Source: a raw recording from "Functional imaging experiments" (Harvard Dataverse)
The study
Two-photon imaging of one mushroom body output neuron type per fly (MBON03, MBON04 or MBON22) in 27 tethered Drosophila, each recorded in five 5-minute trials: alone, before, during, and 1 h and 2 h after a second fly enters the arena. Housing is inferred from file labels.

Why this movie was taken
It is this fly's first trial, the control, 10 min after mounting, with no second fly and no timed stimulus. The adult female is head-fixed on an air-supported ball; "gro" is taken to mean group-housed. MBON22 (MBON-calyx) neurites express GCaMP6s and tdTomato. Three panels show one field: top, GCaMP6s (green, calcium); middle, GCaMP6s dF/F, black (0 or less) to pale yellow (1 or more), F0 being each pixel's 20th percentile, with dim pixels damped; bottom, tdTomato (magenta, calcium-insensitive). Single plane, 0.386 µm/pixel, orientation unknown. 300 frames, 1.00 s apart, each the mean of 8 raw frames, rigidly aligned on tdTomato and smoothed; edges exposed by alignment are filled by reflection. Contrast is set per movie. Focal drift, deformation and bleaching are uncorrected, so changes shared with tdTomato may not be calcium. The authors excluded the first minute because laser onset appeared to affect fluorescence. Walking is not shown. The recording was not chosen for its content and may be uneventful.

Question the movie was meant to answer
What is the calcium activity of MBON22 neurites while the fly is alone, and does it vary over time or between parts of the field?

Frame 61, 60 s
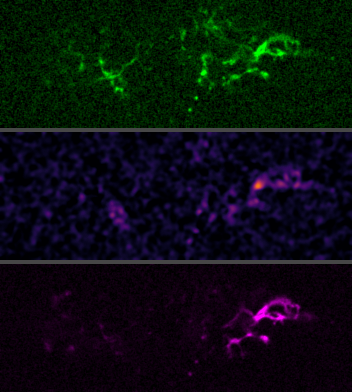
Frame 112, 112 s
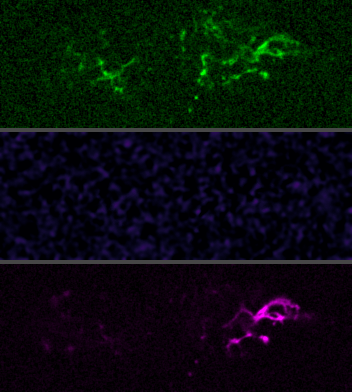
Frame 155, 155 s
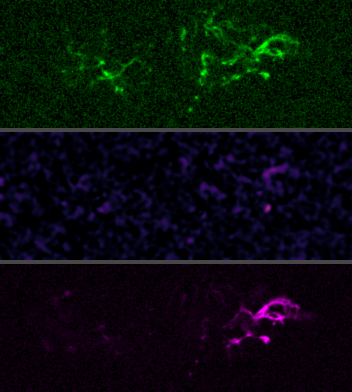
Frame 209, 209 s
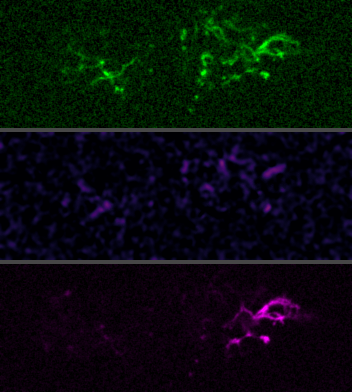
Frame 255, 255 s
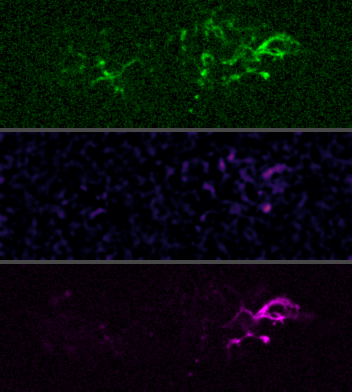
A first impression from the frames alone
One genetically defined cell type splits into two neurite sets with nearly independent slow calcium. From the notes' measurements: the loop and lower branch fluctuate almost as one (correlation about 0.9), the other set is coherent at 0.6-0.7, and the two are related at only 0.1-0.2, although the upper tuft lies beside the loop. In 250-255 s the second set falls about 16% while the first holds or rises. Adjacency without correlation suggests cell identity or compartment matters more than position. Inference: the sets may be the left and right MBON22, each of which projects to both sides, or dendrite and axon of one cell. If they are the two cells, their outputs are not locked together at rest.

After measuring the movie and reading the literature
Two tangled nerve-fibre sets have separate calcium rhythms
In one fly, fine branches labelled as a single memory-neuron type separate into two sets, each present on both sides of the brain and each with its own calcium rhythm in most recordings, which points to two different cells, although whether they are the left and right copies of that neuron is untested.

First, what is missing or unfavourable. This is one fly, one plane, five trials. Cell identity was not tested: no somata, tracing, driver information or other flies. The one anatomical test I could run went against the first reader's preferred reading: set B mirrors itself across the midline (0.48-0.65) better than set A mirrors set B (0.34-0.44, at an implausible midline). The visible midline fibre could not be assigned.

What is seen. Raw green is dominated by focus and does not show the claimed grouping cleanly: left arbor and tuft are at -0.48. Once motion seen in tdTomato is regressed out with cross-validation, loop and lower branch correlate at 0.92, left arbor, tuft and central varicosities at 0.60-0.79, and pairs across sets at -0.13 to 0.09. The plain green/red ratio, with no regression, agrees. Results hold in both halves, in the stillest frames and with 2-16 red components. One event, at 249-253 s, lowers set B by 17-18% on both sides while A moves 5%.

Clustering without anatomy gives two groups that match the red/green ratio in 5 of 5 trials. The first reader proposed that clusters following tdTomato brightness would refute the finding. Bleed-through was tested and does not explain it: A's residual is unrelated to A's own red, B is coherent without much red, and red residuals lack the split except for some within-A structure at 1 h.

The strongest evidence crosses the midline. Red-rich left fragments follow the right loop rather than their red-poor neighbours in 15 of 16 fragment-trials, about five physical fragments. Set-B segments follow B on the other side rather than A in 62 of 68; all six failures are at 2 h. Matching pieces on both sides argue against dendrite versus axon of one cell and for two cells.

Which cells is inferred. One MBON-calyx per hemisphere with bilateral crepine terminals (PMC4273437) permits a left/right pair; the lateral-medial layout makes a second labelled type nearly as likely.

Independence is not general: within the chance level in 3 of 5 trials (0.14, -0.12, 0.06), above it at 1 h and 2 h, where the estimate depends on correction.

Processing. One-second averaging and smoothing could blur sets together but not create a split; a single plane could distort the mirror test; alignment on bright-red neurites stabilises A best, but left A fragments and left B share that motion and still separate.

Nearest opened paper: PMC12889419, lateralised odour responses in larval MBONs. Left as new: separable resting signals in one adult MBON22-labelled field. The source paper was not found.

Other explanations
1. A second cell type in the driver line (about 0.35-0.4). For: mirror test, lateral versus medial layout, different R/G. Against: literature allows two MBON22s in one field. Driver not stated in the record, so untested. It would keep 'two cells' but remove 'one cell type'.

2. Dendrite versus axon, or compartments of one cell (about 0.08). For: no tracing. Against: each set has matching pieces on both sides, and the red/green gap (1.24 vs 0.15 medians) is large for one cell; the gap shrinks in later trials (0.32-1.13 at 1 h).

3. Focus drift/deformation (about 0.04). For: dominates raw green; in raw green the left A fragments do not follow A in 4 of 5 trials (0.24, -0.18, -0.05, -0.42, -0.74), so the cross-midline result depends on correction. Against: the plain G/R ratio gives it without regression (A vs left A 0.39, 0.74, 0.71, 0.51, 0.33); red residuals do not.

4. tdTomato bleed-through (about 0.03). Against: A residual vs A red 0.00-0.06; red-poor B is coherent by itself. Unfavourable: red residuals keep some within-A structure at '1h' (0.26).

5. Partial rather than full independence: accepted for later trials. '1h' A-B 0.22-0.36 and '2h' 0.10-0.17 in the main pipelines; alternatives at '2h' run from 0.11 to 0.63, highest with the lightest correction.

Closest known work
Nearest, opened: PMC12889419 (passages; journal version PMC13537232 seen in search only). Larval Kenyon-cell odour responses are nearly ipsilateral and some MBONs keep stimulus side. Same idea of lateralised MBON activity; differs in being larval, odour-evoked, with unilateral ablation. Left as new: resting, intermingled, separable signals in an adult MBON22-labelled field.

PMC4273437 (passages): one MBON-calyx per hemisphere, bilateral crepine terminals. Anatomy only in the passages read.

PMC10225628 (passages): larval calyx MBON-a1/a2 project to both hemispheres, a1-left presynaptic to a1-right. Odour-evoked calcium; resting left-right independence not found in the passages.

PMC7909955: adult connectome, only passing mentions of MBON22 found. PMC10945696: no match. PMC7582864 (passages): social attraction and gamma Kenyon cells, not MBON22.

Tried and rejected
- Raw green clustering: gives focus-sensitivity groups, not the sets.
- Lag up to 20 s between sets: no consistent lag (10, 4, 12, -1, 19 s, mixed sign).
- Midline fibre as a link to set A: inconclusive.
- Strictly two-component R/G distribution: two beat one by BIC in 5 of 5 trials, but three tie in 'alone' and 'during' and win in '2h'.
- Mirror symmetry as support for a left/right pair: came out against it.
- Rise in coupling at 1-2 h as a social effect: one fly, fixed order, changed focal plane; not pursued.

